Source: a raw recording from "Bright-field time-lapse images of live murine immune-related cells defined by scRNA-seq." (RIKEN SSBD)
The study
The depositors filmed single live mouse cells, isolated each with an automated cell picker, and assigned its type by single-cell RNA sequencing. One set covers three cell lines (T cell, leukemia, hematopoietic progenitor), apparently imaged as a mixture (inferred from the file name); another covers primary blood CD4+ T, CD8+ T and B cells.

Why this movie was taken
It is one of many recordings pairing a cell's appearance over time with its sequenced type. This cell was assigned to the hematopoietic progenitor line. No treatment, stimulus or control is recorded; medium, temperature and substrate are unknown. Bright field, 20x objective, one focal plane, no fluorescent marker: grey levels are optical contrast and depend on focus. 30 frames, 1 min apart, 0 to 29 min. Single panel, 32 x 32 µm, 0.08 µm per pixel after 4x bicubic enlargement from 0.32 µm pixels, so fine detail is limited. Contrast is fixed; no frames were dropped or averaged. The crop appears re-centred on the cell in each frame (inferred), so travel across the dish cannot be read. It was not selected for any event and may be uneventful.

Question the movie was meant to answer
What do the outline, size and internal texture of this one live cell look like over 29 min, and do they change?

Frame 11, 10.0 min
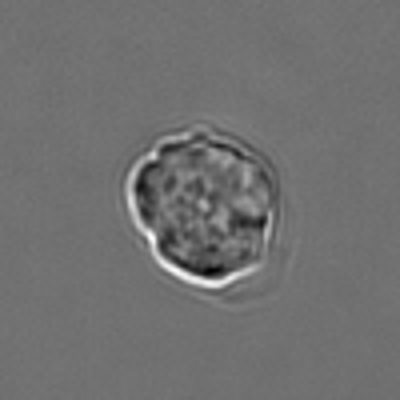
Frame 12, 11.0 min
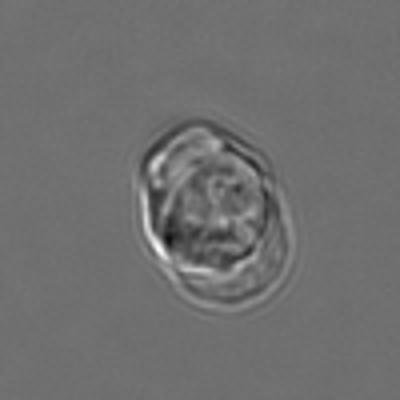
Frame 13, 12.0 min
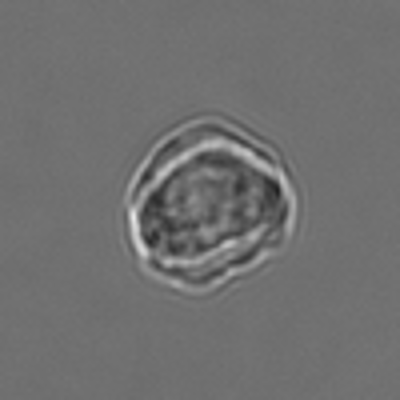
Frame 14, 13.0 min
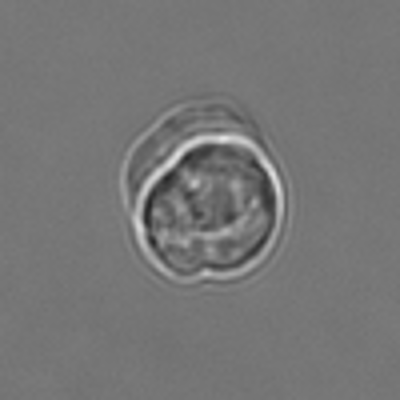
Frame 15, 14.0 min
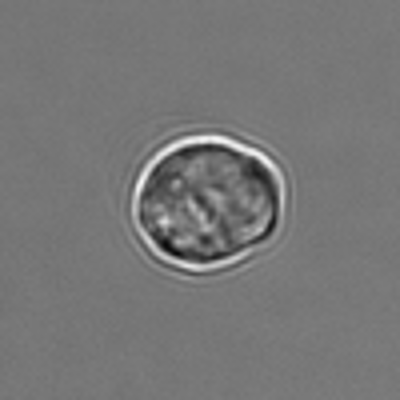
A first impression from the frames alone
The protrusive burst may be one hidden forward step: the body moves out of a trailing rim and into a leading lobe. The notes treat the two opposite protrusions as separate events, but the five frames read as an ordered handover. At 10 min the granular body fills the main outline, and only a very faint arc lies about 2.5 µm beyond its lower flank. At 11 min that lower lobe is distinct but nearly free of granules. At 12 min the lobes on both sides have similar depth and the granular body lies between them. At 13 min granules reach the lower edge, and only a pale sheet remains on the upper side. At 14 min there is a compact body with barely visible lines outside the upper flank. A cell that pushes out a clear leading lobe, moves its contents into it and withdraws an emptied rear would give this order, which resembles the steps of bleb- or lamella-driven amoeboid movement known in other cells. Because the crop appears re-centred, a net step of about 3 µm would be invisible. Locomotion is an inference; drift during acquisition or chance order of unrelated lobes could give the same sequence.

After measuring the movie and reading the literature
Pale lobe swaps sides on a travelling cell
One mouse blood-progenitor cell showed a thin pale lobe on one side and two minutes later one on the other side, but it was already travelling about 20-30 µm a minute past its background, so this was not a single hidden 3 µm step.

What cannot be tested comes first. One crop per minute, re-centred, in one focal plane, does not show whether the pale lobes are one structure, what drives the cell, or whether the background texture belongs to the dish or the optics. The proposal also needs a net step of about 3 µm, and that test came out against it.

The shape change is seen once, in one cell. The outline enlarges in frames 11-14 of 30 (157-177 µm2 against 137-153 elsewhere). A faint shoulder lies beyond the lower-right edge at 10 min, a distinct lobe there at 11 min, and a separate lobe at the upper left at 13 min, with pale rims on both sides at 11-12 min. Flow of contents into the same lobe is not shown: interior texture is lost from minute to minute.

Re-centring hides travel, but the faint background can be registered. Its shifts add up, and a spot in another movie confirms them to within a pixel for three steps. In this movie 22 of 29 steps pass a mirrored-frame null and 20 of the 22 point down-right, median 21.3 µm. Of the four burst steps, two are resolved, about 30 and 32 µm, the first marginally; the other two are not. One step just after the burst passes the null with a small shift in a different direction, which does not fit steady travel.

So the cell does travel toward the lower lobe, but about ten times too far, and equally large steps come before the burst. Step size shows no significant link to outline change (rho 0.28, p 0.20, n 22), although that number cannot exclude a moderate one. I infer that the lobes are probably not the engine.

The engine is unknown. Down-right travel occurs in three of six movies, from three plates, all of the progenitor line, but a third progenitor comparison movie and two T cell movies show none; I claim nothing about cell types. A common direction suggests passive carriage. Against this, a neighbour appears only in frame 20 and so does not move with the cell, and in other2 a neighbour also shifts relative to the tracked cell. Attached neighbours would do the same.

No swap was seen in any of five other movies viewed in full. Rolling, two unrelated lobes, or a lobe passed rearward all remain possible. The nearest paper I opened describes side-bumps moving rearward on swimming Dictyostelium, at a much lower cell speed. What is new is modest: one unrepeated example, and evidence that hidden travel can be recovered from these crops. Uncropped frames every few seconds, with neighbours tracked, would decide.

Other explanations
1) Single hidden 3 µm lobe-led step: 0.04. For: the lobe axis and order agree with the travel direction. Against: 2 of 2 resolved burst steps are about 30 µm.
2) Repeated active movement in which such lobes take part: 0.2. For: lower-right lobe leads, upper-left trails; neighbour does not co-move. Against: no step-shape link, 0 of 5 repeats, common image direction.
Within the best reading, how the lobe changes side is open: 3) rolling or turning carries one lobe round, about 0.35; for, a knob shifts round the outline of other4 in frames 9-17, one cell; against, rims on both sides in frames 12-13, and texture loss is no larger than in stationary cells. 4) Two unrelated lobes in chance order, about 0.3; one event cannot exclude it.
5) Focus change or double exposure of the lobes: 0.05; lobe outlines differ from the body outline, but one focal plane only.
6) Stage or optics drift as the source of travel: 0.06; against, three movies show no net travel and the frame-20 neighbour leaves within a minute.

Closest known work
Nearest opened: PMC3212573 (passages), Dictyostelium in suspension: pseudopods become side-bumps that travel to the rear at about 13 µm/min while the cell swims about 3 µm/min. Same: a bulge changes from front to rear within minutes. Differs: organism, bumps tracked continuously, cell much slower. PMC4328143 (opened, passages): stable-bleb zebrafish progenitors, 17 µm/min under confinement, with a stable pear shape. Same: similar speed, clear lobe. Differs: our cell is mostly round and confinement is not recorded. PMC4649139 (opened, passages): haematopoietic stem and progenitor motility in marrow; no lobe swap in passages read. PMC5054523 (opened, passages): transwell migration of EML cells; no single-cell speeds in passages read. PMC12148041 and PMC9337749: abstracts only. Left as new: one unrepeated example in a mouse progenitor-line cell, and the recovery of travel from background texture in these re-centred crops.

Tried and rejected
Registration limited to 40 px failed for most main frames because shifts are larger. Heading-constrained search fills in extra steps but assumes the direction, so counts here use the unconstrained search. Automatic pale-lobe segmentation missed visible lobes, so its zeros are not used. Interior correlation cannot test rolling, since stationary T cells score as low. Gain 3 view saturated. Crop artefacts: re-centring hides the travel and can make neighbours jump, but cannot create a lobe on one side; 4x bicubic enlargement cannot create a feature 2 µm (6 native px) from the edge; no frames were averaged according to the record. Focus effects on lobe contrast are not excluded.

